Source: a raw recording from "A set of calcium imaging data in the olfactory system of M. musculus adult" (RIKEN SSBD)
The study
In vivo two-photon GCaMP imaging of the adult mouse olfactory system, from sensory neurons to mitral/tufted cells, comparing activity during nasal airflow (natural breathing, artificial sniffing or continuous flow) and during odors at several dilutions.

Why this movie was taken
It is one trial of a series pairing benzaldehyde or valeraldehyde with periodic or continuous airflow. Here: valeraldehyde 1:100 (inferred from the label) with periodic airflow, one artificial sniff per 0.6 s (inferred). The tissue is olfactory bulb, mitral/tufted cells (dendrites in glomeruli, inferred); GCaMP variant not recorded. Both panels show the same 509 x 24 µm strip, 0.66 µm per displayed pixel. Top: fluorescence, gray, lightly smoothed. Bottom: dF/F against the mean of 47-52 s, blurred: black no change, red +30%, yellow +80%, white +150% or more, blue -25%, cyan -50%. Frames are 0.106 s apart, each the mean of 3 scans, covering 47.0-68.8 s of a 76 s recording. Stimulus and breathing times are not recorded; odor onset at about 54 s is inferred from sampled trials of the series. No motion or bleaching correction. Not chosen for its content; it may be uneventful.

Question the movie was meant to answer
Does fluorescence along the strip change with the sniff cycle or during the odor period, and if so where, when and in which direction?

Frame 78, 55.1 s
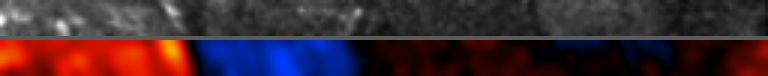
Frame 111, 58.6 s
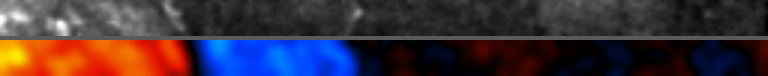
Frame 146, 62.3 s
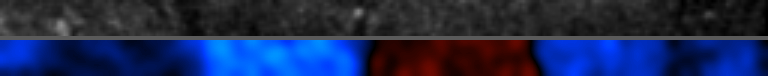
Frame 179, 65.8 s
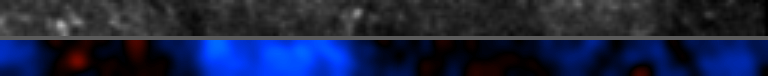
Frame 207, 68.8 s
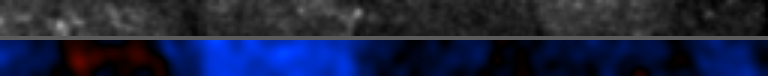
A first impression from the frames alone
Post-odor depression does not rank with each region's own preceding odor excitation. Seen: all these regions are low at 61.3 s, but by 63.2 s the strongly excited inner neighbour is back at or above its mean and repeatedly reaches about +5 to +10%. The second glomerulus and far end, only weakly excited by odor, stay about 10-20% low for seconds. The outermost neighbour, also strongly excited, stays low too. Inference: fatigue set by a region's own activity is a poor single explanation. Glomerulus-specific lingering inhibition, or different resting drive, fits better. The notes mention fatigue but do not use the inner neighbour as a counterexample.

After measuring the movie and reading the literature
Post-odor dip does not follow odor excitation
In one imaged strip of a mouse's olfactory bulb, patches fell below their resting brightness after an odor, and how long each stayed low went with which patch it was rather than with how strongly the odor had excited it.

The mechanism is untested: these movies show output only, from one field, with one or two trials per condition. What can be tested is whether a patch's dip after odor follows its own excitation.

In the main movie it does not. Valeraldehyde raised the outermost left region by 62%, the inner left by 37%, the second glomerulus (G2) by 7% and the far end by 3%. At 1.7-4.3 s after it ended they sat at -12.0, -0.7, -18.1 and -14.9%. The observation is confirmed, except that +5 to +10% in the inner region is the peak of single sniffs. The replicate agrees (r = 0.94).

Across the six movies the claim needs narrowing. Just after offset a more weakly excited G2 or far end dips deeper than a strong left region in 11 of 23 pairs, which is chance. By 1-4 s it is 15 of 23, and by 5.6-7.6 s 21 of 23. Of the outer, inner, G2 and far regions, inner is least depressed late in 6 of 6 movies. Region identity thus matters most for recovery. Slow axial drift could imitate part of that; the lateral shift is below half a pixel, but baseline drift exists. Blur, averaging and missing offset subtraction distort size, not the main ordering, which survives in gray.

Several results go against the first reader. Inner is a weak counterexample to fatigue, being less excited than outer. After benzaldehyde (+97%) it stays at -13.0 and -8.9% at 1-4 s. In the left territory stronger excitation goes with a deeper 1-4 s dip in 4 of 4 periodic movies, though not in the two continuous ones clearly, and it reverses late in both benzaldehyde-periodic movies. Over excited region-trials rho is about zero (-0.08 to 0.22, n = 28, non-independent).

One of my own arguments also fell. G2 seemed to dip less after benzaldehyde, but the odors converge by 5.6-7.6 s, so slow decay of the larger response explains it. What remains is sniff-locked output: after valeraldehyde it drops to about a fifth in G2 and a tenth in the far end (2 of 2), and not after benzaldehyde (2 of 2). Baseline sniff responses differed between those trials, so state or order is a live alternative.

Own-output fatigue alone is therefore unlikely; fatigue as a contributor is not excluded. Lingering inhibition and hidden input adaptation both fit. PMC13066794 already reports persistent post-odor suppression in mouse glomerular output and argues against simple adaptation. The new part is small: this region ranking and airflow modulation after odor. Input imaging with baseline-matched trials would decide.

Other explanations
1. Own-output fatigue as the single cause (about 10%; as a contributor it stays likely).
For: in the left territory column-wise rho(odor, dip) at 1-4 s is -0.51 to -0.81 in 4/4 periodic movies; inner dips more after benzaldehyde (+97% odor; -13.0, -8.9%) than after valeraldehyde-periodic (+37, +40%; -1.9, -0.5%).
Against: the left-territory relation is +0.17 and -0.23 in the two continuous movies at 1-4 s and reverses to +0.72 and +0.33 late in both benzaldehyde-periodic movies; movie 133 inner dips -10.8% after +10%; G2 and far dip without strong excitation.

2. Sensory-neuron adaptation hidden from net output (about 30%, inside the best explanation). Compatible with loss of sniff-locked modulation; untestable here.

3. Resting drive or baseline state (about 20%). Baseline sniff amplitude does not predict the dip (rho -0.19, p 0.37, 24 region-trials). But baseline F0 of G2 ranges 0.13-0.53 across movies and its baseline sniff amplitude is 7-8% in valeraldehyde against 13-17% in benzaldehyde movies. Not controlled.

4. Slow focus drift or bleaching (about 10-12% as main cause of the late ranking). The late ranking is just what region-unequal decline could imitate, and drift exists before odor. Against: abrupt change at offset, sub-pixel lateral stability, recovery of G2 within 134 and 135, replicate profile r = 0.94.

5. Projection or display. dF/F without offset subtraction, a 4 um blur, 3-scan averaging and 8-bit colour alter magnitudes and mix edges. They cannot by themselves create the main-movie ordering, which survives in gray. Excerpting at 68.8 s of 76 s prevents seeing full recovery.

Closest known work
Nearest: PMC13066794 (opened). Two-photon imaging of mouse mitral/tufted glomerular dendrites, 5 s odors; ON and OFF population vectors are anticorrelated (median angle 123.8 deg), OFF responses persist, and simple sensory adaptation is judged insufficient. Same: post-odor suppression in glomerular output and the argument against simple fatigue. Differs: average inverse relation over hundreds of glomeruli; here there is no consistent relation across six regions. Left as new: only the within-strip region ranking and the sniff-locked modulation after odor under artificial airflow, in one field.

PMC8474650 (opened): 62/500 output glomerular measurements had complex dynamics not seen in input; adaptation over repeats, not dip against excitation.
PMC8059884 (opened): suppressed mitral/tufted calcium often accompanies suppressed glutamate input; favors the input rival.
PMC4585128 (opened): habituation roughly uniform across glomeruli regardless of initial response; tests later odor responses, not baseline.
PMC5719977 (opened): mitral adaptation during a 40 s odor scales with initial response, the opposite relation.
PMC13116878 (opened): glomerulus-specific basal activity, partly airflow-driven.
PMC3610170 (opened): offset sniff changes in awake mice. PMC8275716 (opened): nothing decisive in the passages read.

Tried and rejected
- Inner as a clean counterexample to fatigue: rejected for the early window; it is less excited than outer and stays depressed after benzaldehyde. It does stand out late (6/6).
- G2's mean dip as odor-specific: withdrawn; the two odors converge by 5.6-7.6 s.
- Sniff-locked loss special to G2: rejected; far loses more, G1 also falls (0.43, 0.24), outer 0.55, 0.36, inner 0.72, 0.42 after valeraldehyde. Outer and inner also lose modulation after benzaldehyde (0.54, 0.54 and 0.27, 0.43).
- Sniff loss as noise: post-odor G2 amplitude 1.8 and 1.6% exceeds off-frequency noise 0.3%; far's 0.5 and 0.3% is at noise 0.4%, so its response is essentially gone.
- Baseline sniff amplitude predicts the dip: no.
- Lateral motion, duplicate frames, saturation, black clipping as cause: not supported. Axial drift not measurable.
- Universal inverted ON/OFF map: not seen; all-column rho -0.64 to +0.49.
- First onset detector mis-timed 130 and 131; redone in a check. Their 'recovered at +0.5 s' values in a check for inner, G2 and far reflect odor decay and are not used.

